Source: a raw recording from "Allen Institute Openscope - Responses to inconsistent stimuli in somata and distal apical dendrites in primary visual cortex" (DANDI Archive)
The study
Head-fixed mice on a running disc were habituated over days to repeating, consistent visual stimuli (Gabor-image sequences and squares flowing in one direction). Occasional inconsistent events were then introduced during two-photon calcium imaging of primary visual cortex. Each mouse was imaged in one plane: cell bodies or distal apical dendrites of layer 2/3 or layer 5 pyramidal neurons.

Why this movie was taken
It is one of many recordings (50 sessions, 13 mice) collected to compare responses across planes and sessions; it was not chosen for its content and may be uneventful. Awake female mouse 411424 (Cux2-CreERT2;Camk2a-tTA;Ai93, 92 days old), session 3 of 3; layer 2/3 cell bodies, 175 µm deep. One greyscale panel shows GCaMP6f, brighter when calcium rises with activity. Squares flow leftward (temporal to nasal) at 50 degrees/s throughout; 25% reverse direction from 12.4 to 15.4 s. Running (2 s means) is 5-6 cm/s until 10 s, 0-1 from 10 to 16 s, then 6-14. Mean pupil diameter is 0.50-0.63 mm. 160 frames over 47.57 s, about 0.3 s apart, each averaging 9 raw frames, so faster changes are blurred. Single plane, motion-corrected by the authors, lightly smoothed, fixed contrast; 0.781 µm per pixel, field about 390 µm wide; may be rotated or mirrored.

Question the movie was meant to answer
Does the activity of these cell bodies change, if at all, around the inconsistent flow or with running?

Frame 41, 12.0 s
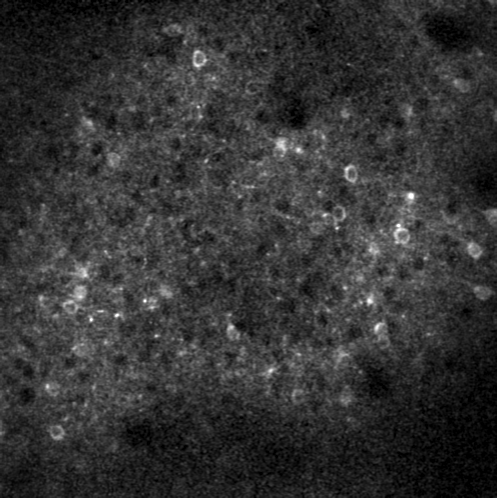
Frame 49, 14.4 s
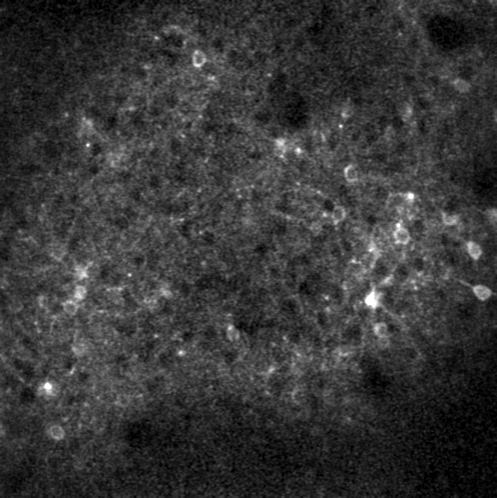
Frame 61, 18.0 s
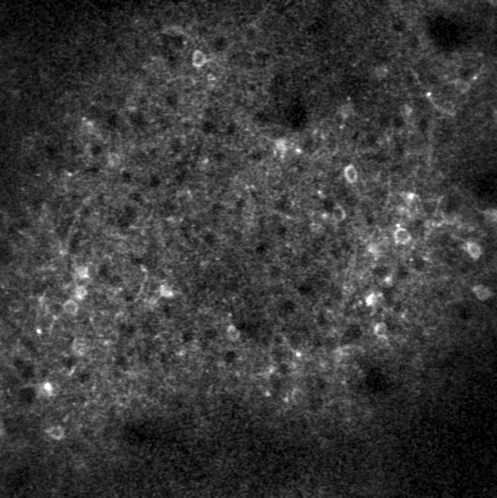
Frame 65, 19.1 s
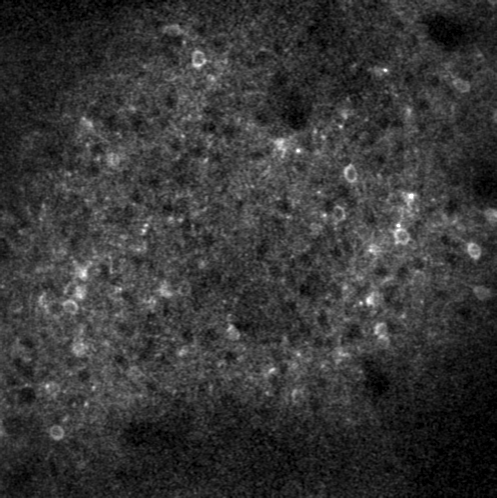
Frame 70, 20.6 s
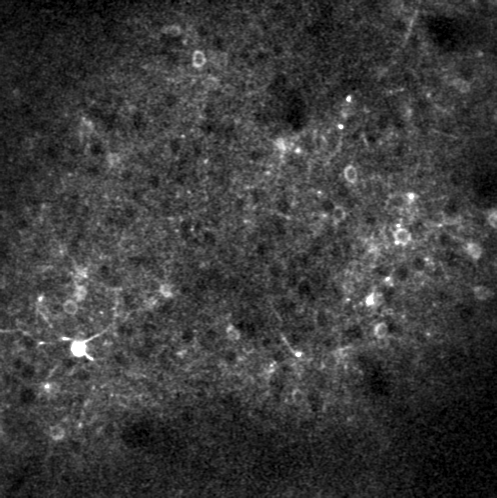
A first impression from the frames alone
A field-wide rise starts late in the reversal, before the 2 s running averages show the mouse moving. Frames and the earlier measurements: puncta multiply and neuropil rises about 5% from 13.8 s, 1.4 s after flow reversal, three cells are bright together at 14.4 s, and the rise grows to a peak at 18.0-18.5 s. The mouse is nearly still until about 16 s. Inference: it could be a delayed response to inconsistent flow, an arousal change that precedes movement, or preparation to run; possibly the reversal itself prompted the running. One trial cannot separate these.

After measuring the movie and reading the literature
Visual cortex brightens as a mouse starts running
In one recording, the visual cortex of a resting mouse brightened briefly about 1.4 s after some moving squares changed direction, and more strongly some 2 s later as the mouse ran and its pupil widened; the strong rise looks like the known effect of waking up to move, while the cause of the brief one cannot be told from one trial.

What could not be tested comes first. There is one reversal in this movie, behaviour is known only as 2-s means, and no clip offers repeated reversals and running onsets. Cause and the exact order of calcium and movement are therefore untested.

What is seen. A quarter of the squares reverse at 12.4 s while the mouse rests. For 1.2 s little changes. Neuropil then climbs to +2.8% at 14.4 s, falls to +0.8% at 15.3 s with the reversal still on, and climbs again from about 15.6 s to +5.6% at 18.0 s. The reader's 5% thus describes the second phase. The second phase exceeds every comparable change in the same mouse's still movie; the first is unusual for this movie's quiet start but not beyond that still movie's swings.

Many early puncta flash together: 21 of 72 share one time course, and 71% of those lit at 13.8 s relight at 15.0 s. One axon, or a few in concert, is an inference. Groups as large appear at other times here and in 4 of 5 other movies, so they mark ordinary neuropil activity, not the reversal. The number of active cells is within chance.

The late rise is best read as V1 brightening with a large arousal change and start of running from rest (about 80%). All 3 of 3 pupil dilations of at least 0.10 mm in the opened movies came with a rise, two of them in the Gabor movie with no reversal. The rule is not general: only 6 of 14 dilations of at least 0.04 mm, and 0 of 3 speed increases in movie 923, came with a clear rise; neuropil and pupil even run opposite in 923 (-0.42).

The early transient is open: pre-movement arousal (40%), a delayed response to reversal (35%) or chance (25%). Small image shifts at 14.1 and 15.0 s hint at a fidget, by a margin of 0.01 px. Against that, three of four other flow movies rise within 2 s of reversal, and the same mouse, still, shows a similar bump at 1.5-2.4 s. "Before movement" is also insecure: a 14-16 s mean of 1 cm/s allows a start near 15.5-15.8 s.

The source group reports mean L2/3 responses to counter-flow, and tested running and pupil for Gabor violations; this event is not reported in what I read. Activation before walking is established, nearest in PMC5105162. Left as new is only this setting, on one trial, so the finding is ordinary.

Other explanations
R1. Delayed sensory response to reversal (early transient, about 35%). For: 3 of 4 other flow movies rise within 2 s; the same mouse, still and with no clear dilation (818), is +6.0, 4.4 and 4.7% over baseline at 1.5-2.4 s after reversal, much like +4.9, 6.1 and 5.8% here; the source group reports mean L2/3 responses to counter-flow. Against: almost nothing in the first 1.2 s here, whereas 923 and 818 rise at once (+3.4, +2.7% in the first frame); 818's own swings are as large.
R2. Reversal startled the mouse into arousal and running (about 20% as the trigger; separate question from R1). For: 923 also has pupil 0.60 to 0.69 mm and a speed change (slowing) after reversal. Against: no dilation of at least 0.04 mm at reversal in 818, 794 or 932; one trial.
R3. Chance fluctuation (early, about 25%; late, under 10%). Early rank 0.88-0.97 by method; cells within null; large puncta groups are common.
R4. Focus, motion or background artefact (about 5% for the late rise, 10% as main cause of the early one). Shifts at most 0.3 px; puncta sharp and decaying; but background rises with the early step and z movement is untested.

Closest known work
Nearest: PMC5105162 (opened in part). Same: in mouse cortex, noradrenergic and cholinergic axon activity and pupil rise before walking onset; axons lead pupil by about 1.0 and 0.5 s. Differs: neuromodulatory axons, not L2/3 pyramidal neuropil; no flow reversal. Left as new: only this cell class and stimulus setting, on one trial.
PMC10238096 (opened in part): axon activity and whisker movement precede walking. Same difference.
PMC5883328 (opened in part): V1 depolarises at running onset. Differs: widefield voltage.
PMC10963032 (opened in part): non-visual L2/3 pyramidal cells respond at locomotion onset and to visuomotor mismatch. Differs: somata, virtual tunnel.
PMC8655498 (opened in part): V1 responds to flow perturbation; speed changed reliably in 19 of 47 sessions and did not explain responses. Differs: electrophysiology, stopping gratings.
PMC10860604 (opened in part): same dataset, mean counter-flow response.
PMC5519560 (not opened, abstract): V1 neuropil modulations coherent across cortex.

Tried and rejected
Could not be run: reversal-aligned against running-aligned averages at full rate; onset of movement within the 14-16 s bin; z-motion. Came out against the claim: active-cell coincidence; uniqueness of the shared puncta; general neuropil-pupil coupling (6 of 14 dilations) and speed coupling in 923 (0 of 3). Corrected from my first report: "no sustained rise" in the still movies was too strong, because 818 has +3.1%, rank 0.94. Method failures: first puncta detector too permissive (about 230 per frame); quantised medians; band jitter did not separate running from rest, which weakens the image-shift hint of a fidget. One-axon identity is inferred from common timing only; continuity not traced.
Processing: averaging 9 raw frames (0.3 s) cannot create a rise over seconds, but blurs onset and order within 0.3 s; 2-s behaviour means hide when movement began; fixed contrast and 0.03% saturation do not matter; the 47.6 s excerpt leaves one trial.

